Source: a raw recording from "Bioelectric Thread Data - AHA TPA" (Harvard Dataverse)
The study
Bioelectric threads are fibrin threads seeded with human iPSC-derived cardiomyocytes (WTC-GCaMP6f line), meant to carry excitation between pieces of heart tissue. The collection tests them in culture, between engineered tissues and sutured into a perfused rat heart.

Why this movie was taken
It is one of repeated trials (unpaced, 1 Hz, 2 Hz, other tissue paced) on a single preparation, so trials are not independent samples. Two linear engineered heart tissues (upright bars) are bridged by a thread (crossbar), day 2 of coupling. The left tissue is stimulated: 8 pulses, at 0.29 s and then every 1.000 s; a pulse need not produce a response. Left panel: raw fluorescence, grey (di-4-ANEPPS, a voltage dye, per the data dictionary). Right panel: -dF/F, 0-5%, black-purple-orange-pale yellow; bright = depolarised. 409 frames of 20 ms, each averaged from 1 ms frames, 0-8.18 s, the whole recording; faster events are blurred. Change is against a 2 s running baseline, lightly smoothed and damped in dim areas. Motion is not corrected, so flicker at edges can be movement; glow beside tissue can be scattered light. Contraction blocker use and µm per pixel are unknown.

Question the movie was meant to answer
When and where does the signal change in the two tissues and the thread, and how does this relate to the stimuli?

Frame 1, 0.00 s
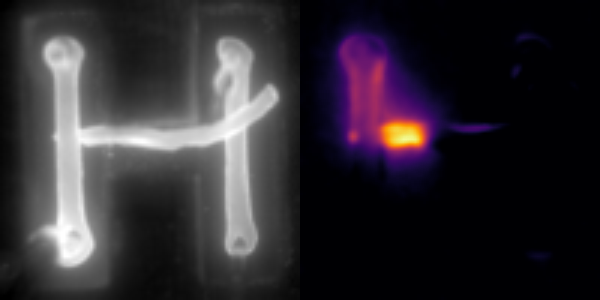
Two strips of engineered heart tissue are bridged by a fibrin thread seeded with human iPSC-derived cardiomyocytes. In such cells, sodium and calcium currents fire an action potential, and gap junctions pass the depolarising current to neighbours, so a wave spreads only where myocytes are electrically continuous and excitable. Here di-4-ANEPPS reports membrane voltage. The experiment asks whether beats paced in the left tissue enter the thread, cross it and excite the right tissue after only two days of contact; the tissues could also beat independently.

The preparation is not at rest, although the first pulse is still 0.29 s away. The left tissue appears depolarised in its upper half, down to about the thread junction, while its lower half stays dark. The thread segment next to that junction gives the strongest signal and ends abruptly; beyond it there is only a faint sliver along the thread's edge, and the right tissue shows only faint edge traces, which may be movement. This activity is probably a spontaneous beat or the tail of one begun before recording. The abrupt end could be a wavefront, a conduction barrier or a patch of better-staining or moving myocytes; one frame gives no direction, and the glow around it is probably scattered light.

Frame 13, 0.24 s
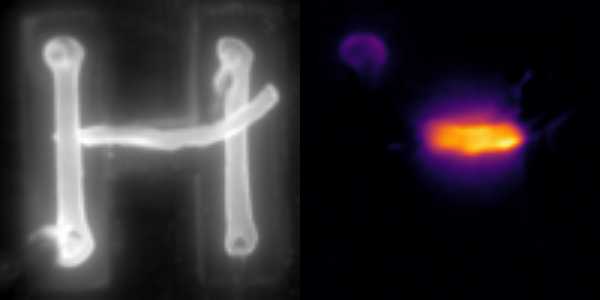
The thread is conducting an excitation wave from the left tissue toward the right one, before any recorded pulse. Its depolarised front advances fairly steadily over about two-thirds of the gap, reaching the right tissue's near edge by 0.24 s, so the abrupt end noted at 0.00 s was a moving wavefront, not a fixed barrier or staining patch. The thread's myocytes are therefore electrically continuous along this stretch, probably through gap junctions.

Behind the front, the thread repolarises from the left junction from about 0.12 s. Each site seems to stay depolarised for roughly 0.2 s, though the running baseline may alter that figure. In the left tissue, signal disappears near the junction first and lingers at the upper end, suggesting the beat had travelled upward, unless action potentials simply last longer there. Its origin remains unknown, perhaps spontaneous or a pre-recording pulse.

The right tissue shows only thin edge streaks, possibly movement, so transmission into it is not yet shown.

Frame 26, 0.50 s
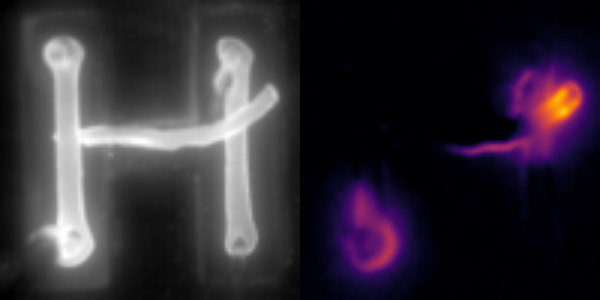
The left tissue now starts a new beat at its lower end, while the earlier wave finishes crossing the thread. Depolarisation appears around the lower bulb by about 0.36 s, some 70 ms after the 0.29 s pulse, and strengthens and creeps upward by 0.50 s. A hooked strand touches this bulb and is probably the pacing electrode, since unpaced trials of the preparation lack it. Time and place therefore suggest capture, although one response cannot exclude coincidence.

The earlier wave passes over the right tissue and fills the thread's free end by about 0.46 s, while the thread behind it repolarises. A thin line persists along the thread's lower edge, perhaps contraction or late-repolarising cells.

From about 0.46-0.50 s the right tissue shows its first broad signal, just above and below the crossing, about 0.15 s after the front passed over it. This may be delayed transmission: a few new junctions would need time to charge the larger tissue to threshold. Scattered light, movement or an independent beat remain possible until the signal spreads along the tissue.

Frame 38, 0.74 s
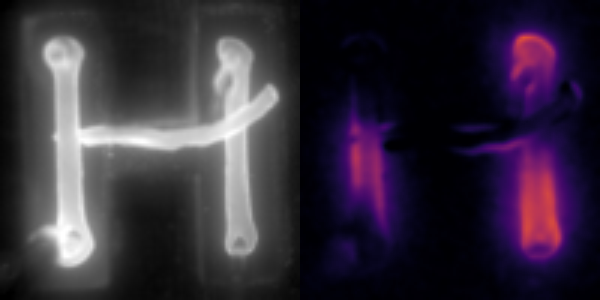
The right tissue is now conducting a full action potential that starts where the thread crosses it. From about 0.5 s its depolarised region lengthens steadily both ways, reaching the upper end at about 0.61-0.66 s and the lower end at about 0.72-0.74 s, while tissue beside the crossing already repolarises. This ordered spread argues against scattered light or movement and supports delayed transmission from the thread; an independent beat starting at exactly that spot and time is possible but unlikely. The driving beat predates the pulse at 0.29 s, so this response should not be credited to that stimulus.

The pulse's probable response is still in the left tissue, climbing to the thread junction by about 0.7 s as the lower bulb repolarises. It has not visibly re-entered the thread, apart from a faint trace at the junction. Its climb is about a third slower than the right tissue's downward spread, perhaps because the left tissue has not fully recovered from its previous beat.

The thread's lingering edge line is now joined by a streak on its opposite edge, making movement likelier than late repolarisation.

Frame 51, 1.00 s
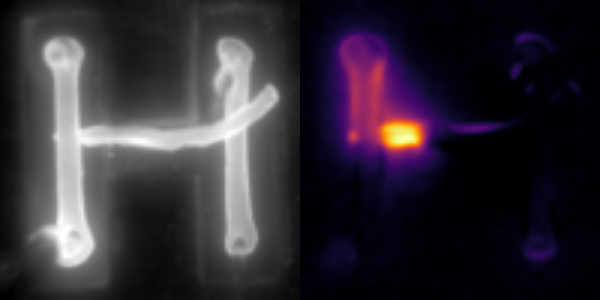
The left tissue's new beat is now exciting the thread, completing in the left tissue the upward course suspected for the first beat. Depolarisation climbs from the junction to the upper end by 1.00 s while the lower half recovers. The thread's first segment fires only at about 0.88-0.92 s, roughly 0.2 s after the wave reached the junction, and its front then advances steadily. That segment had repolarised long before, so the delay probably reflects a weak supply of current through a sparsely coupled joint. The source may be weakened further by the rate: in unpaced trials of this preparation, when the wave comes up from below after a pause of 2 s or more, the same joint delays it by only about 0.1 s.

The right tissue repolarises outward from the crossing, its ends last, so recovery follows activation order. The streak on the thread's upper edge persists well ahead of the new front, again favouring movement.

The state at 1.00 s closely matches that at 0.00 s. A 1 s rhythm was thus probably already running, making an earlier pulse before recording more plausible, although a spontaneous rhythm with a similar period remains possible. Repeated excitation every second would also leave the left tissue incompletely recovered on each beat, so the slow climb still fits that explanation.

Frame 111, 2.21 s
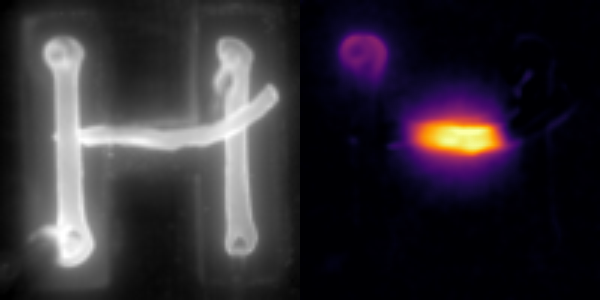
The preparation is carrying beats one for one from the left tissue through the thread to the right, with two beats in transit at once. The wave that probably began with the 0.29 s pulse continues along the thread, reaching its free end at about 1.43 s. The right tissue fires beside the crossing at about 1.48 s, is depolarised well above and below it by 1.60 s, and its ends are last to recover at 1.80 s. Total delay is therefore about 1.2 s, longer than the pacing interval, so this response should not be credited to the 1.29 s pulse.

That pulse is followed by a new beat in the lower left bulb by 1.40 s, which climbs the left tissue and occupies mid-thread by 2.21 s. The states at 1.00 and 2.00 s nearly match, as do those at 1.20 and 2.21 s, strengthening the case for pacing capture. The repeated lag at the crossing makes an independent right-tissue beat less likely, and suggests weak but, at this rate, dependable coupling. The thread's edge streaks recur at the same phases, consistent with contraction.

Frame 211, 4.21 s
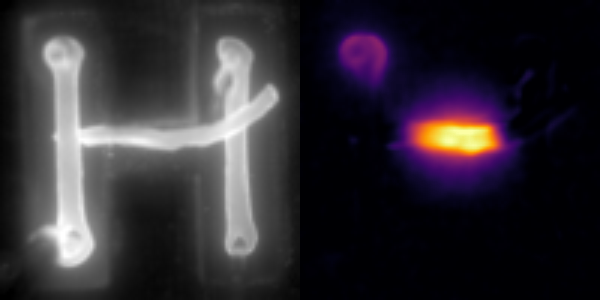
The preparation keeps conducting one to one, but its total delay is creeping up. The lower left bulb fires at the same lag after every pulse, about 0.09 s and constant within a few milliseconds, as expected of capture. Farther along the path the lag lengthens slightly: the wave in mid-thread at 4.21 s runs some 20 ms later in its cycle than the one at 0.2 s, and the right tissue beside the crossing about 35 ms later. The growth is gradual and no beat is lost, so it is not yet a joint failing beat by beat. Mild fatigue, accumulated incomplete recovery or an effect of the excitation light could each cause it.

The latest cycle keeps its order: the left tissue's lower bulb is depolarised by 3.45 s, after the 3.29 s pulse, the right tissue responds from the crossing at about 3.5 s, probably to the 2.29 s pulse, and the thread's first segment fires at about 3.9 s. A spontaneous 1 s rhythm looks unlikely, because the same preparation, when unpaced, beats slowly and irregularly.

After the thread repolarises, the streak shifts from its lower edge to its upper edge, suggesting the thread is displaced and returns, by its own contraction or by being pulled.

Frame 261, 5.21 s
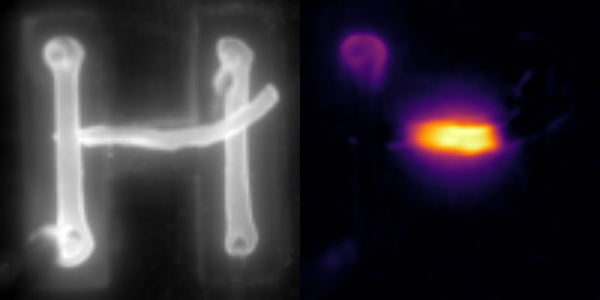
The preparation completes another one-to-one cycle with no beat lost. The wave ends mid-thread at 5.21 s, with the left tissue's upper end still depolarised, essentially as at 4.21 s. Pulse, left-tissue conduction and thread entry keep nearly the same relation; over the recording so far each joint's delay has lengthened by less than 10 ms, too little to threaten conduction at this rate.

This cycle also shows one-way traffic. The right tissue fires around the crossing at about 4.5 s, and its wave runs to both ends by 4.64-4.76 s, yet no wave returns along the thread. Refractoriness is the likely reason, since the thread's cells at the crossing have only just repolarised. The joints themselves are not one-way: when the other tissue was paced in a separate trial, its beats entered the thread, crossed it in the opposite direction and excited the tissue that is paced here. Refractory thread cells would prevent an echo beat from colliding with the next wave, which enters the thread at about 4.9 s.

A faint signal beside the left tissue's lower bulb from about 4.87 s precedes the 5.29 s pulse. It lies along the strand that is probably the pacing electrode, while the bulb itself remains dark, so it is probably movement and does not argue against capture.

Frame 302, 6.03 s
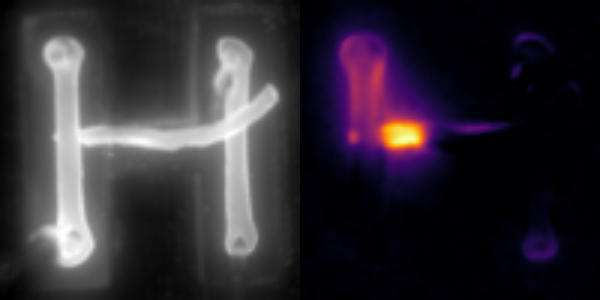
The preparation repeats its one-to-one cycle, and 6.03 s reproduces the phase seen at 1.00 s: the left tissue is depolarised in its upper half, the thread's first segment has fired, and only the right tissue's lower tip is still recovering. This interval shows that the joints, not the thread, add the extra delay. The wave passes over the crossing at about 5.34 s and fills the thread's free end by 5.49 s, while the right tissue beside the crossing fires only at about 5.5 s and is broadly depolarised on both sides by 5.61 s. Thread myocytes are therefore probably coupled better to one another than to the tissue, which is also a large load for a few young contacts to charge. In cultured heart-cell strands, opening abruptly into a large sheet likewise delays or blocks the wave (PMC4201087).

The left joint also waits. After the 5.29 s pulse, a beat from the lower bulb reaches the junction by about 5.75 s, but the thread's first segment is still unfired at 5.89 s. The left wave's slow climb persists through these regular beats, so it is not a one-off. Unpaced trials show this tissue conducting about half as fast again after pauses of nearly 3 s, so incomplete recovery at 1 Hz probably contributes on every beat.

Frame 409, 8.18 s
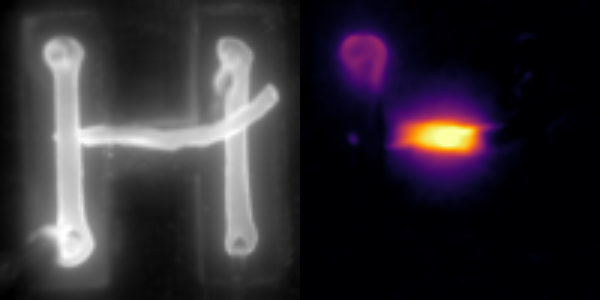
The preparation ends as it began, carrying each left-tissue beat through the thread to the right tissue. The wave occupies the same mid-thread stretch at 7.18 and 8.18 s. The 7.18 s wave, which probably began with the 6.29 s pulse, reaches the thread's free end at about 7.46 s, excites the right tissue beside the crossing at about 7.51 s and reaches its lower end by 7.80 s.

The last pulse, at 7.29 s, is followed by firing in the left tissue's lower bulb by 7.42 s and in the thread's first cells at about 7.91 s. The recording stops before that beat reaches the right tissue.

A pulse's effect thus arrives beside the crossing about 1.22 s later, against 1.19 s for the first pulse. This small lengthening is spread over left tissue, thread and both joints, and costs no beat. The time is spent on left-tissue conduction, thread conduction and a delay of roughly 0.15-0.2 s at each joint. Weak early coupling probably causes those delays, but gap junctions were not imaged. The bulb's fixed lag to all eight pulses strongly favours capture, and the ordered sequence favours thread-mediated transmission, yet without a cut thread the latter is not proven.

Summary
Cardiomyocytes in the left tissue, the thread and the right tissue act as one slow relay: each depolarised region supplies current that brings the next to threshold. A wave was already in the thread at 0.00 s. It filled the thread's free end by about 0.46 s and was followed by right-tissue firing from about 0.46-0.50 s, spreading from the crossing to both ends by 0.61-0.74 s.

After the 0.29 s pulse, the left tissue's lower bulb, probably touched by the electrode, depolarised by about 0.36 s. That beat climbed to the junction by about 0.7 s, entered the thread at about 0.9 s and was followed by right-tissue firing at about 1.48 s. The cycle then repeated every second, with two beats often in transit. The thread carried nine waves, one before any recorded pulse and one per pulse thereafter, with no drop-out. The lag from pulse to right tissue crept up from about 1.19 to 1.22 s. The last wave reached mid-thread at 8.18 s, where the recording stops.

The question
Largely answered. After each pulse the left tissue's lower bulb fires within about 0.1 s, the thread's first segment at about 0.6 s, and the right tissue from the crossing at about 1.2 s (not recorded for the last pulse). Frames at 0.50 s show the left and right starting points; 2.21, 5.21 and 8.18 s show the repeated thread wave.

Capture is well supported: the bulb's lag is constant within a few milliseconds for all eight pulses, and in two unpaced trials the same preparation beat irregularly, mostly 1-3 s apart. The wave at 0.00 s precedes the first recorded pulse but fits one about 0.7 s before recording. Transmission through the thread is strongly favoured by the ordered spread and by a trial pacing the other tissue, in which the wave crossed the thread in reverse. A cut thread would be needed for proof.

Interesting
1. The left joint delays entry into the thread by roughly 0.2 s, although a large tissue driving a thin thread should be an easy load. The delay depends on rate: for upward beats in unpaced trials it is about 0.1 s after pauses of 2 s or more and 0.15-0.18 s after about 1 s. In a trial with pulses at 2 Hz, the left tissue beat about every 0.6 s, yet only two of roughly thirteen beats entered the thread, each after about 0.3 s. The rate dependence is fairly certain; its cause, perhaps sparse gap junctions driven by an incompletely recovered source, is a guess. Grafted engineered tissue coupled to rabbit hearts with delays of 89 ± 50 ms and only at 2:1 to 4:1, which was modelled as field-effect coupling (PMC12477673), so gap junctions are not the only candidate. Connexin-43 staining, a gap-junction blocker and repeat mapping on later days would test it.

2. Excitation travels one way here: no wave visibly returns from the right tissue into the thread. Because the other-tissue trial shows that both joints conduct backward, refractory thread cells are the likely reason; confidence is fairly high. Timed premature pulses to the right tissue would measure how long the thread stays refractory.

3. The left tissue's wave climbs about a third more slowly than the right tissue's spreads downward. Much of this is probably incomplete recovery: the left tissue's lower half conducts about half as fast again after pauses of nearly 3 s, whereas the right tissue changes by only about a tenth. Why the left tissue is so rate-sensitive is unknown; density, maturity or handling by the electrode might differ. Confidence is moderate, because only one preparation was seen. Calibrated conduction velocities at several rates, pacing each tissue in turn, with histology, would test this.

